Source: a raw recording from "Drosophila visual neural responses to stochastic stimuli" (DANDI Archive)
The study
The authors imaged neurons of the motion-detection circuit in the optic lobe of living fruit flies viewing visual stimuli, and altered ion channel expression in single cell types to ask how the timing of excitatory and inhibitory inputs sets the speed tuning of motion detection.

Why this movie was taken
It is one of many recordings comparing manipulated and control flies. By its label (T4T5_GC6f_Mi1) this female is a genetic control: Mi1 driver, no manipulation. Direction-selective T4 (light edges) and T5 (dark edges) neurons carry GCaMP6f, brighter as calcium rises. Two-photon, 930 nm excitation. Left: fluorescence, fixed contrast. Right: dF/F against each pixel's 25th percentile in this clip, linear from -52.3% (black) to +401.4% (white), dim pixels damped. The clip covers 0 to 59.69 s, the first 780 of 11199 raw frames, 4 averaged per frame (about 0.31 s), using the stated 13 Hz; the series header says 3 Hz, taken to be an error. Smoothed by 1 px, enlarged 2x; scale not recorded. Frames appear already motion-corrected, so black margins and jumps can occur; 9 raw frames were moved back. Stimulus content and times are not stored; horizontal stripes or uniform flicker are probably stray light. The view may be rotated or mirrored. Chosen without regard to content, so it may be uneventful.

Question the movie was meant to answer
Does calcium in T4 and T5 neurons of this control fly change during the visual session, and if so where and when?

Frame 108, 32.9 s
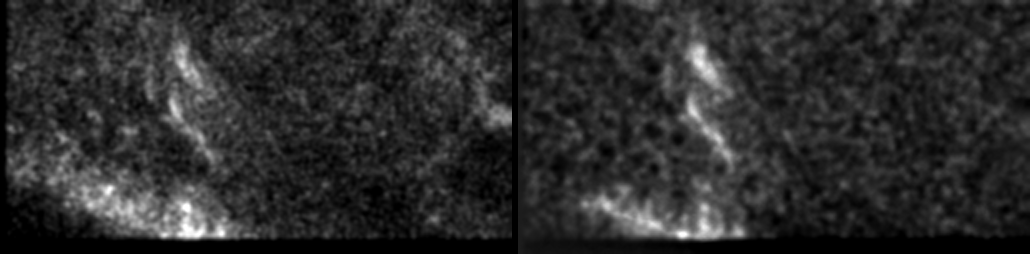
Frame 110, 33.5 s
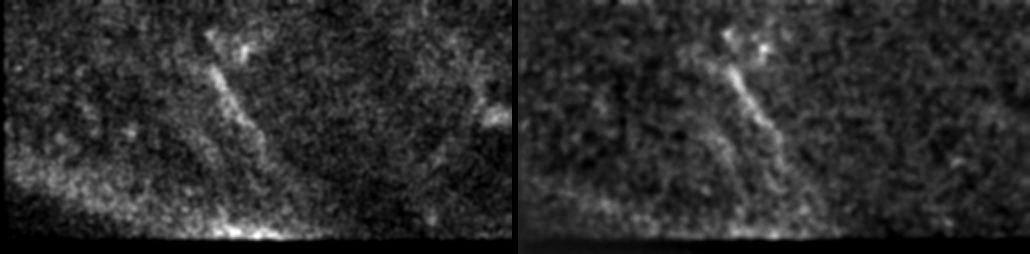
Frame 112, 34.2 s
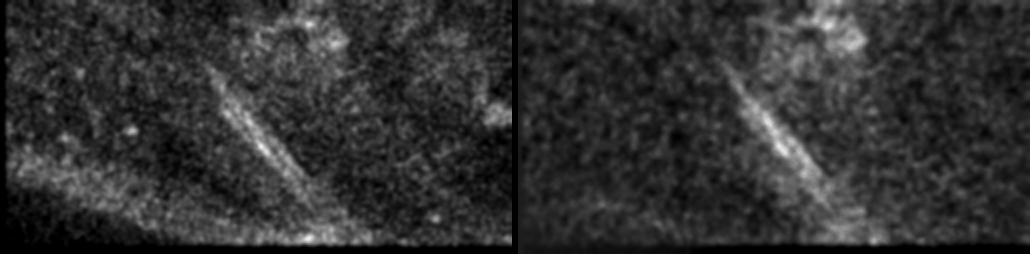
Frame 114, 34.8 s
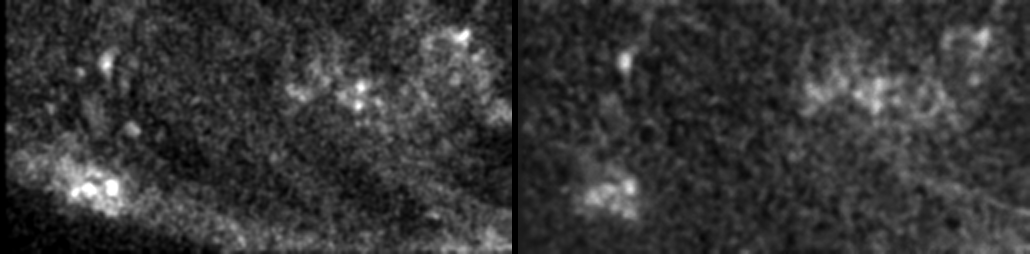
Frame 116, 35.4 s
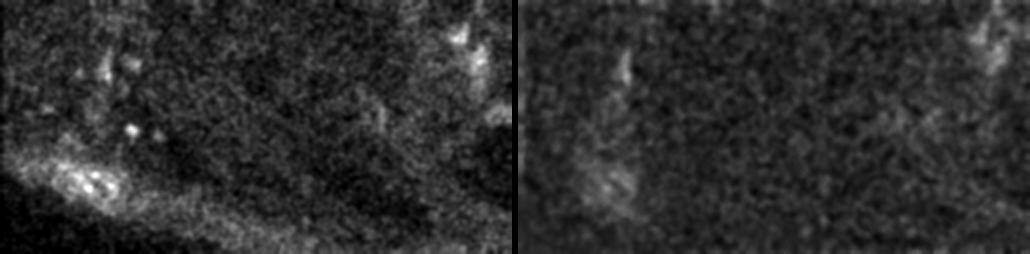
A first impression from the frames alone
The patch where the first wave ended fires again late in the oppositely travelling third response, then fades without spreading. Frames: by 34.8 s, while the third response is still active in distant outer clumps, the stretch where it began is strongly calcium-loaded again. It stays in place and fades by 35.7 s. The patch and the neurite above it at 35.4 s closely match, in position and texture, those at 14.2 s, the end of the first wave, which travelled the other way. No matching reactivation at the starting site was noted in the first wave. Known: a given T4 or T5 subtype should strongly prefer one of two opposite directions. Inference: these cells may be reactivated by a trailing edge of opposite contrast, local reverse motion, a screen change, or weakly directional input. Overlapping processes from different subtypes could also look identical. It is not explained by one simple edge crossing.

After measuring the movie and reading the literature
One motion-cell patch fires twice during one sweep
In one sweep in one fly, a small patch of motion-sensing nerve fibres lit up and then lit up again about two and a half seconds later, just as the brain settled after a jerk; it was seen once, the cause is untested, and the fibres may not be the same ones both times.

What is untested comes first: the cause. There is no stimulus log, no eye or body tracking, no cell-type label, and the clip holds one third sweep, so 'fires twice' rests on 1 of 1 sweeps, in 1 of 6 movies.

T4 cells report moving light edges and T5 cells moving dark edges, each subtype preferring one direction (established). The claim is that one patch of processes fires at the start of the third response and again near its end.

The observation holds. The patch peaks at 32.6 s (dF/F 1.06), falls to 0.05, peaks again at 35.1 s (1.48), and the neurite above reaches 1.43. All 9 double-peaked blocks, of 150 active in that wave, lie in this patch; the first wave has 0 of 253. Frame averaging cannot make peaks 2.5 s apart. The texture resembles the first wave's end (high-passed r 0.65-0.72), but the third wave's own onset also beats the quiet limit of 0.41 (0.54-0.56), and that onset was out of focus.

Background light rises in waves 1 and 3 and falls in 2 and 4 in 6 of 6 movies, so these are probably light-edge and dark-edge sweeps. The dark corner shows no overall darkening at the reactivation, though it is noisy and two other movies dip near then. A trailing dark edge is therefore unlikely, not excluded. None of 5 other flies shows an equivalent. The patch also answers weakly in the dark-edge sweep at 24.0 s (0.48), which does not fit a purely T4 site.

The first reader missed a large brain movement. Static spots fall to a quarter to half of normal brightness and recover at frames 114-116, as the patch fires. Defocus alone should not make the late transient, since these signals halve in under half a second or so. But the cells at 32.6 s and 35.1 s need not be the same; 'these cells may be reactivated' is not shown, and overlapping subtypes remain possible, as the reader allowed.

Retinal saccades are known to activate fly motion neurons (PMC10103069). Brain returns coincide with patch firing at 34.8 and 24.3 s, but not at 1.5, 9.8 or 20.0 s: 2 of 5. I put a movement-driven response at about 30%, barely above late receptive fields in overlapping processes (27%), for which the right-hand clumps peaking in the same frame is evidence.

The source paper could not be opened. This is a real single event of undecided cause.

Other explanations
1. Different overlapping processes whose receptive field the same light edge reached late (about 27%, close to the leader). For: right-hand clumps peak in the same frame (115); patch and right clumps fire within about 0.3 s of each other in wave 2. Against: breaks the smooth map along the band; no patch response at 11.7 s or at 47.1 s.
2. Focus artefact as sole cause, cells coming back into plane (about 13%; likely contributory). For: focus spots recover at frames 114-116. Against: these signals halve in about 0.3-0.5 s, so cells excited at 32.6 s should have faded by 35.1 s, and the patch decays while focus stays good. It does weaken any claim about the same or different cells.
3. Weak direction selectivity, or delayed rebound of the same cells (about 15%). Against: late peak exceeds the first; neurite barely seen in the first, but that comparison is spoiled by defocus.
4. Trailing opposite-contrast edge, local reverse motion on screen or screen change (about 8%). Against: background does not fall overall; 0 of 5 other flies with similar response timing show it; adjacent band x 62-80 has only a trace (5.3 against 33.8 at onset). For: background in two other movies (other3, other5) dips at about 35-36 s (other5 0.060 to 0.053), possibly neural signal; a small local element would be invisible in stray light.
5. None of these (about 7%).

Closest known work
Nearest opened: PMC10103069 (passages read). Drosophila retinas follow visual motion with counter-saccades in flight; receptive fields shift; saccades under 1 degree evoke direction-selective responses in HS and VS cells. Same: head-fixed fly, motion pathway. Differs: electrophysiology in tangential cells with the eye tracked; nothing about one T4/T5 patch after an edge. What is left as new: one local, late second transient in one sweep; that it is eye-driven is untested.
PMC8769539 (passages read): T4/T5 subtypes cover overlapping visual space, so mixed subtypes in a patch are expected. Differs: axon terminals, trial averages.
PMC5582866 (passages read): null-direction suppression in all T4/T5 subtypes. No reactivation in passages read.
PMC13211874 (passages read): blocking C2 or C3 raises null-direction responses. Differs: manipulation, averages.
PMC5047565 (search abstract only): T4/T5 terminals to diagonal motion.

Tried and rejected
- Trailing dark edge or screen change: disfavoured, not excluded, by background light.
- Registration error: residual shifts at frames 113-117 at most 0.8 px.
- One long response split by defocus: unlikely; neighbouring band and fibres stayed visible and the wave moved on in frames 108-112.
- Repeat in other flies: 0 of 5; other4's many doubles lie mostly in its moving black margin.
- 'Every brain return fires the patch': rejected, 2 of 5. A brief rise at 0.3 s (patch 0.28, left band 0.41) also accompanies a shift, but it is at recording onset and the screen was inferred dark; not counted.
- Same neurites silent at third-wave onset: untestable, focus lost.
- The +16.7-row step at 33.2 s in a check reflects frames moved back during file making, not a measured brain movement of that size.

